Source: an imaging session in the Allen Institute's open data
# The same picture 381 times: how deep cells of mouse visual cortex hold an image and mark a change

A neuron deep in the primary visual cortex of a running mouse was shown the same photograph 381 times in a row, over almost five minutes. It answered at least 380 times.

Nobody planned that test. The mouse was meant to lick when the picture changed, and each premature lick postponed the change. This mouse licked early so often that pictures meant to repeat a handful of times kept flashing for half a minute or more. Its impatience shows what the circuit does when the world stays the same for a long time.

A few cells per picture keep reporting it, with a signal that fades slowly but does not vanish. A new picture boosts the late part of their response and sets off very large events in some cells. Another group falls nearly silent for every picture and fires in the gaps. The mouse's many wrong licks leave almost no mark on the size of the visual response.

## The circuit and the experiment

Primary visual cortex receives the eye's signals through the thalamus. Its layer 5 pyramidal cells collect input from all layers and send output to other cortical areas, the striatum and the midbrain. The 150 excitatory cells described here lay 375 micrometres deep, probably in upper layer 5, although depth alone cannot exclude lower layer 4.

The cells, in a five-month-old female from the Allen Institute's Visual Behavior project, made the calcium indicator GCaMP6f and were imaged 31 times a second. Such imaging misses most single spikes (Huang et al., 2021), so a response here probably means several spikes, and a silent cell may still fire a little. The surrounding mesh of axons and dendrites, the neuropil, also glows, and gives a rough average of the local circuit's activity.

For an hour, one of eight natural images flashed for 250 milliseconds every 750 milliseconds, with grey between. Licking after a change earned water. On 141 occasions a flash was omitted. Steady grey came before and after the task, and a short film ended the session. The images were the mouse's second set, but she had met them in nine earlier sessions, so they were hardly new.

She ran for 88% of the hour and caught 76 of 86 scored changes, typically in 0.36 seconds. She also aborted 1,298 of 1,403 trials by licking early. The image therefore changed only 91 times. The median series of one image lasted 37 flashes, and ten series exceeded 100.

## Each image has a small, dependable team

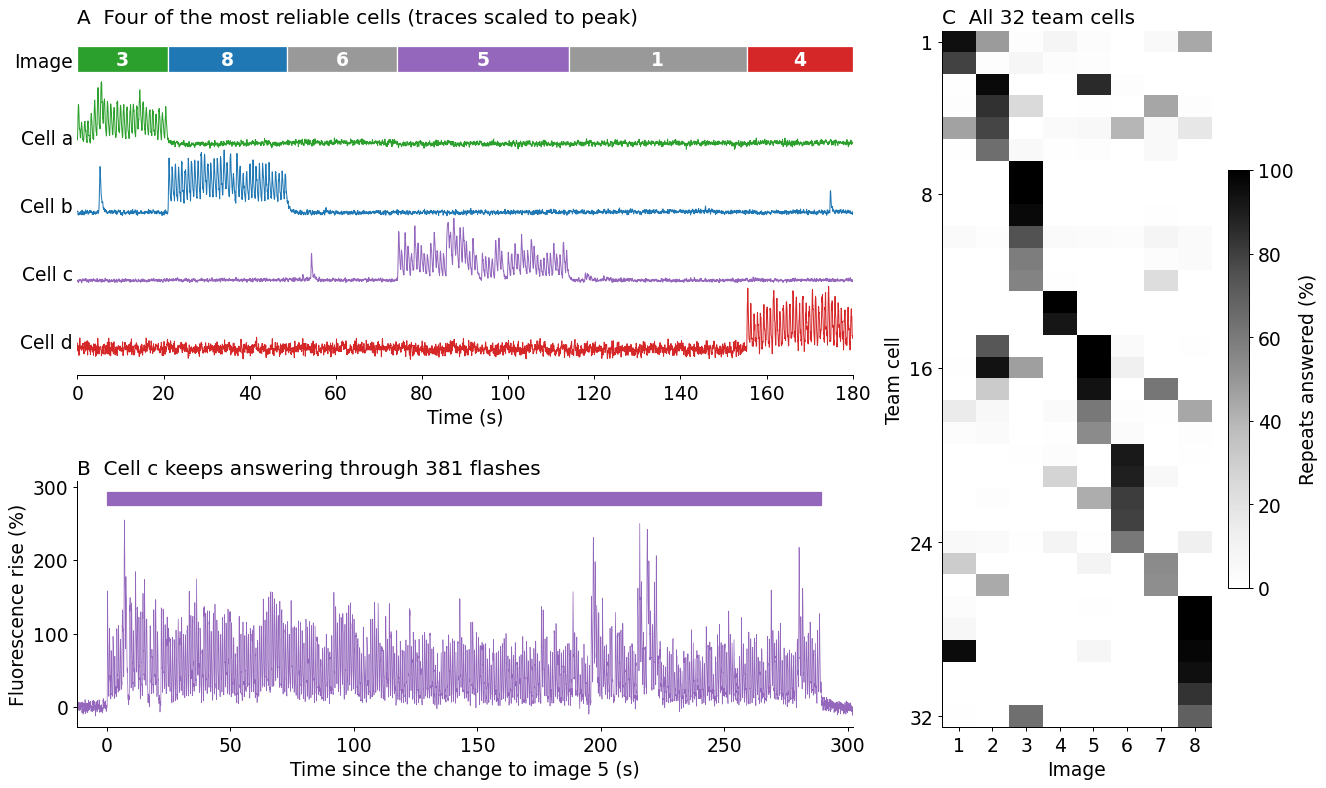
A repeated flash activated on average 6.6 of the 150 cells, against 1.4 in an equal moment of steady grey. These were largely the same cells each time. Every image had a team of two to seven cells that answered at least half of its repeats. In all, 32 cells belonged to a team, 26 of them to only one. Cells picked as members in half of the series answered 73 to 83% of repeats in the other half.

Some were almost perfect. Seven cells answered at least 98% of the repeats of their image. One responded to all 512 flashes of its picture and to about one in a thousand flashes of the other seven. Team responses reached half their peak about 75 milliseconds after the image appeared. Teammates lay no closer together than members of different teams.

The population's response to a single flash identified the image 97% of the time in held-out series, against 18% with shuffled labels. The team cells alone did equally well. They had no monopoly, however: the other 118 cells together reached 92%, or about 60% without their faintest signals, which may include glow from neighbouring fibres.

Many quiet cells were simply waiting for another stimulus. Of 54 cells with less than one calcium event a minute during the task, 22 responded repeatably to the film. The likely explanation for the teams is a close match between a picture and a cell's receptive field. That would drive a few cells far above threshold, where ordinary fluctuations seldom stop them, and leave most below it.

## The response fades over minutes, but not over the hour

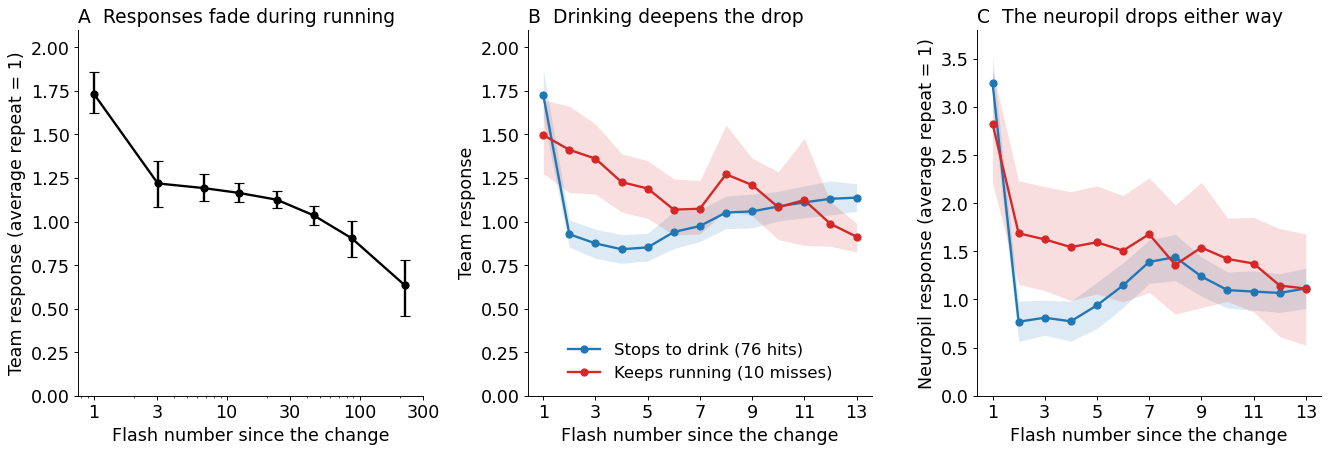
Take a team's average response to a repeat, from the ninth flash onward, as 1. While the mouse ran, the first flash of an image evoked about 1.75. The response was about 1.2 over flashes 9 to 16, 1.04 over flashes 33 to 64 and 0.9 over flashes 65 to 128. Later flashes gave 0.6, though nearly all of them came from two series. Error bars and bands in the figures are 95% intervals.

Within a series, each doubling of the flash count removed on average 0.11 (interval 0.08 to 0.14). The decline survived allowance for running, pupil size, gaze, licking and brain movement, and it remained without the two longest series. Of 17 long series, 15 were weaker at flashes 61 to 100 than at flashes 10 to 20. Half of the 38 pairings of a team cell with its image faded clearly, and none clearly grew.

The signal never ran out. In the longest series the team's response halved over two minutes and then lost little more, though one series cannot establish a true floor. Beyond the hundredth flash of a series, the population still identified the image 83% of the time.

The loss did not accumulate. Responses early in a series averaged 1.09, 1.19 and 1.11 in successive thirds of the hour. The patterns of the first twenty minutes identified 98% of flashes in the last twenty. Bleaching or drifting focus would not reset in this way.

Synaptic depression has been proposed as the short memory behind this task (Hu et al., 2021). A single process that settles within seconds cannot explain a decline still under way after a minute. Several processes of different speeds probably add together, perhaps including slow potassium currents and slowly recovering synapses.

## Drinking deepens the drop after a change

At first sight the teams adapt almost completely in one step. After a correctly detected change, their response fell from 1.75 on the first flash to 0.95 on the second. But the mouse had also just stopped to drink. Over flashes 2 to 5 she moved at 2 centimetres a second, and the response averaged 0.9. By flashes 9 to 13 she was running again and it had risen to 1.1, despite the additional repetition.

The ten missed changes provide a comparison. The mouse kept running, at 28 centimetres a second, and over flashes 2 to 5 the teams averaged 1.3, well above the level after hits on the same images (p of about 0.001).

Fast adaptation did not need the drink, however. On misses the teams went from 1.5 on the first flash to 1.4 on the second, or from 1.9 to 1.4 if the tail of the response, dominated by one cell, is counted. The neuropil response fell in one step on all ten misses, from 2.8 times its repeat level to 1.7. After hits it fell from 3.3 to 0.8.

The sudden drop therefore seems to combine adaptation with a change in the animal's state. Running is known to make responses in this area more sustained (Horrocks et al., 2024), and losing that support is a plausible cause of the extra dip. It may not be the whole cause, because later in a series a speed difference of 30 centimetres a second accounted for only about 0.15. Stopping, licking and swallowing came together and cannot be separated. Ten misses are also few, and five involved the same image.

## A new image boosts the teams' late response

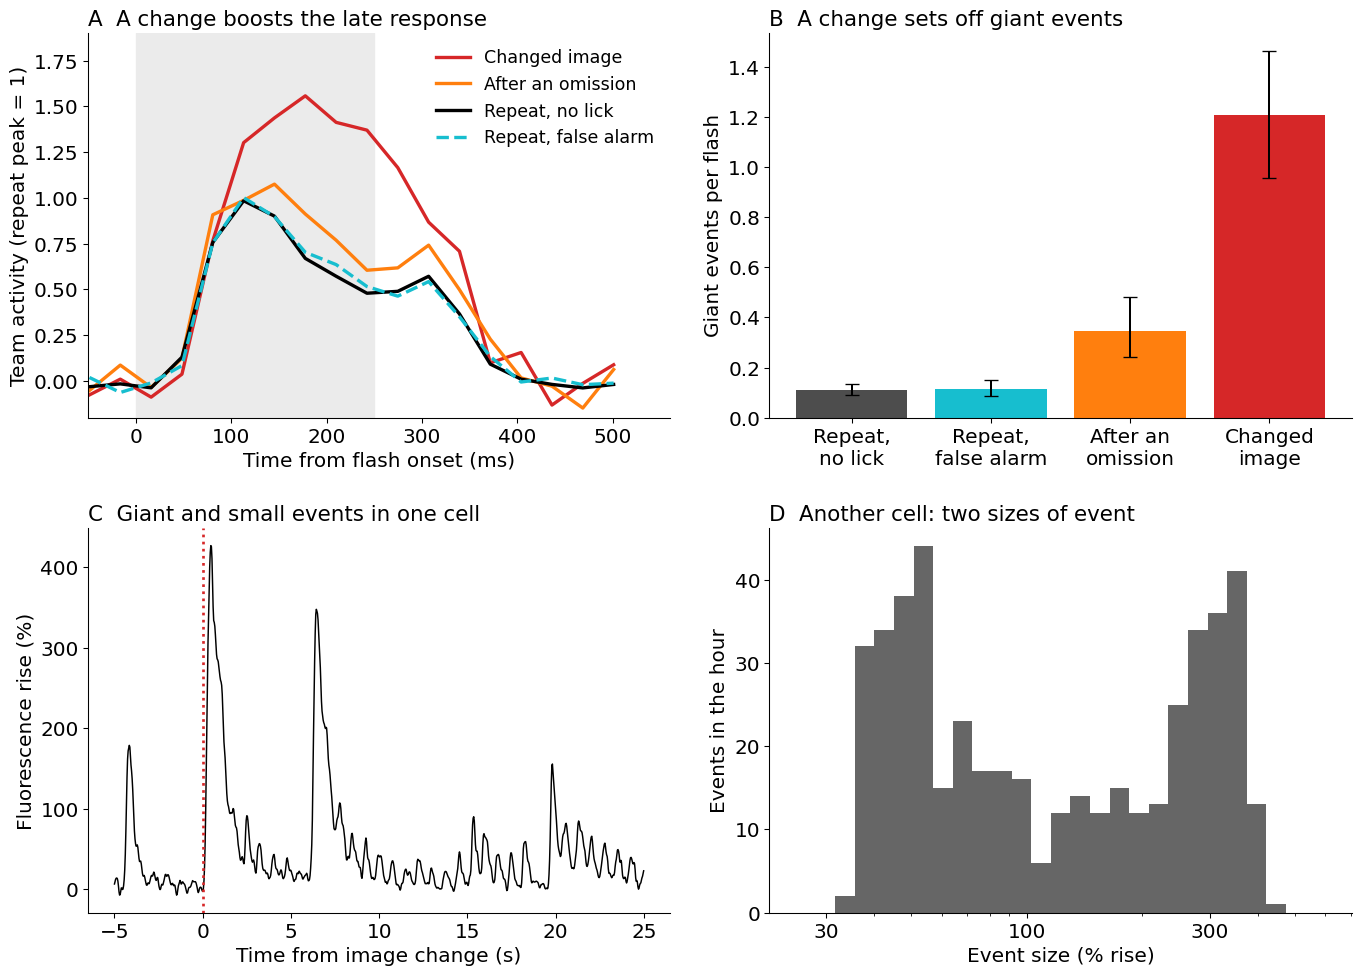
A changed image activated 11.3 cells instead of 6.6, and its team responded 1.7 times as strongly as to a repeat. Counting only the larger calcium events raises that ratio to about four. The extra activity came mostly late. Between about 65 and 130 milliseconds, the teams were at most 1.2 times as active as on a repeat. Between 160 and 320 milliseconds they were more than twice as active. A repeat produced a quick peak that sagged while the picture was still on the screen, whereas a change kept the cells going.

The lick does not explain the boost. The late response was 2.3 times the repeat level on hits and 2.4 times on misses. Nor does the pause in licking that had to precede every change, since repeats after a similar pause evoked an ordinary 0.97.

The circuit around the teams marked a change sooner. The neuropil, whose glow has been subtracted from the team responses, was already about 2.5 times as active as on a repeat between 65 and 130 milliseconds. Repetition thus weakens even the earliest wave of local activity. The teams, picked out because they keep answering repeats, are unusual in preserving their onset.

Perhaps their picture drives them so hard that even weakened input triggers the first spikes, while continued firing needs recurrent excitation that repetition has worn down. Stronger delayed inhibition on repeats would also fit. These are interpretations: calcium signals give only approximate timing, and the inputs to these cells were not measured.

## Giant events come at changes and in the gaps

Most calcium events were modest, with a median fluorescence rise of 44%. The median cell produced one or two a minute, and the busiest tenth of the cells produced roughly 40 to 50% of them.

Twenty-nine cells also repeatedly produced giant events, which at least doubled their brightness and were at least four times the size of their small events. In a typical such cell, small events rose by 32% and giants by about 180%. The largest reached 500%.

Changes favoured them strongly. These cells together produced 1.2 giants per changed flash, against 0.15 per repeat, or 0.11 when the mouse had not just been licking. Much of this is the top end of a generally larger response: enlarging each cell's repeat responses by its own average boost would already yield 0.8. Team cells supplied four-fifths of the giants at changes. Five cells supplied two-thirds, and one alone a quarter.

Most giants occurred away from changes, and about half began in the grey gaps between pictures. In eight cells the event sizes formed two distinct peaks, as if the cell had two modes of firing, while in the others the giants formed a long tail. Most of the two-peaked cells belonged to the gap-firing group described below and hardly ever produced a giant at a change. Giants are therefore not a dedicated change signal.

Nor were they simply saved up during rest: the preceding three seconds were only slightly quieter than comparable moments. They had a modest tendency to coincide. Away from changes, 22% began within a tenth of a second of a giant in another cell, against 10 to 15% by chance, which suggests some shared input. Mice of this very line occasionally have epileptic-like discharges (Steinmetz et al., 2017), but no flash cycle here held more than five giants.

Layer 5 cells in this area have active dendrites suited to firing bursts when input near the cell body coincides with input to the distant tuft (Shai et al., 2015). Giants could be such bursts, but this is a guess. The indicator exaggerates bursts and then saturates, which could itself pile large events into a second peak. The cells with giants were also larger and brighter than the rest, which could reflect either cell type or better focus.

## Wrong licks come without a change signal

One might expect the mouse to lick wrongly when a repeat happens to evoke a response as large as a change. These cells did not behave that way. Of 1,851 repeats on which she was not already licking, 501 drew a lick, with the same 0.36-second delay as a hit. The teams responded with 1.01 on those flashes and 0.99 on the others. Allowing for running, pupil and position in the series, the difference was about 3%, against 70% for a real change. Giants were equally rare in both cases.

The detailed pattern across cells carried little information. It separated false alarms from other repeats with a score of about 0.6, where 0.5 is chance and 1 is perfect. The mouse's state before the flash, together with image identity, already gave 0.61, and adding the cells raised this at most to 0.66. The same cells separated changes from repeats at 0.94.

Omissions were a partial exception. After a skipped flash, the returning image evoked a response of 1.19, and the mouse licked on 60% of occasions instead of 27%. She licked on only about one in eight of the omissions themselves. That fits partial recovery from adaptation being mistaken for a change, as Hu et al. (2021) proposed, though the teams' rise was small and much the same whether or not she licked. Her everyday false alarms may arise elsewhere, with the flash merely timing a lick she was prepared to make. She was already running more slowly before those flashes, at 27 rather than 32 centimetres a second.

## Other cells fire in the gaps

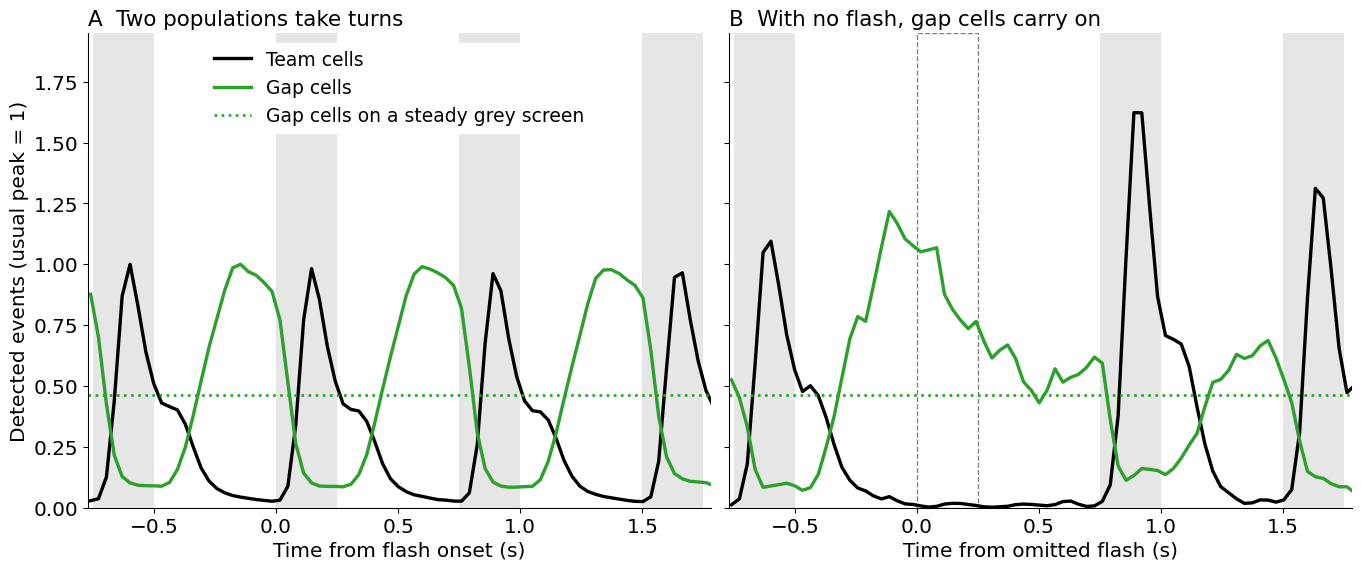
Twenty-four cells, 16% of the population, were more than twice as active late in the grey gap as during the image. They supplied 36% of all detected activity during the task, more than half of it from five cells, and only one also belonged to a team. Their activity collapsed within roughly 0.1 seconds of image onset and returned about 0.2 seconds after the image vanished. These measures and the figure count only the larger events, which magnifies contrasts, including the teams' rise after an omission.

The image really suppressed this group. During a flash its activity was 13% of that at the same moment of an omission, and a fifth of its level on steady grey. Eight of the cells showed clear suppression individually. Late in the gap the group overshot to twice its steady-grey level. All eight images suppressed it, whether the mouse ran or stood. Neuropil glow cannot explain this, because the neuropil brightened with each flash.

Gap cells cared much less about which image was showing. On a scale from 0 for equal responses to 1 for a single image, they scored 0.37 and team cells 0.92. Late in the gap the whole population identified the preceding image only 26% of the time, with chance near 13%. By the end of an omission it was at chance. Little of the picture is held in visible ongoing firing here.

When a flash was omitted, the gap cells carried on and drifted down toward their steady-grey level. Only 2 of the 150 cells became clearly more active than in the preceding gap. Electrical recordings in this task likewise find that visual cortex continues its between-image activity without a distinct response to the omission (Nitzan and Buzsáki, 2025). VIP interneurons in the upper layers differ, ramping up through omissions of familiar images (Garrett et al., 2020).

The simplest mechanism is that every picture recruits broad inhibition. The few well-matched cells would overcome it, while the gap cells would be shut off and then rebound. No prediction of the next flash is needed.

## What this adds up to

In this one patch of one mouse, the identity of the active cells says which picture is present, and goes on saying so for minutes. The strength of their late response says how recently it arrived, although that strength also depends on what the animal is doing. Sparse coding and larger responses to change are well known. The long fading, the drinking dip, the giant events and the nearly normal responses on false alarms are observations from this session that need repeating in other animals. The proposed roles of inhibition, recurrent excitation and dendritic bursts remain untested here.

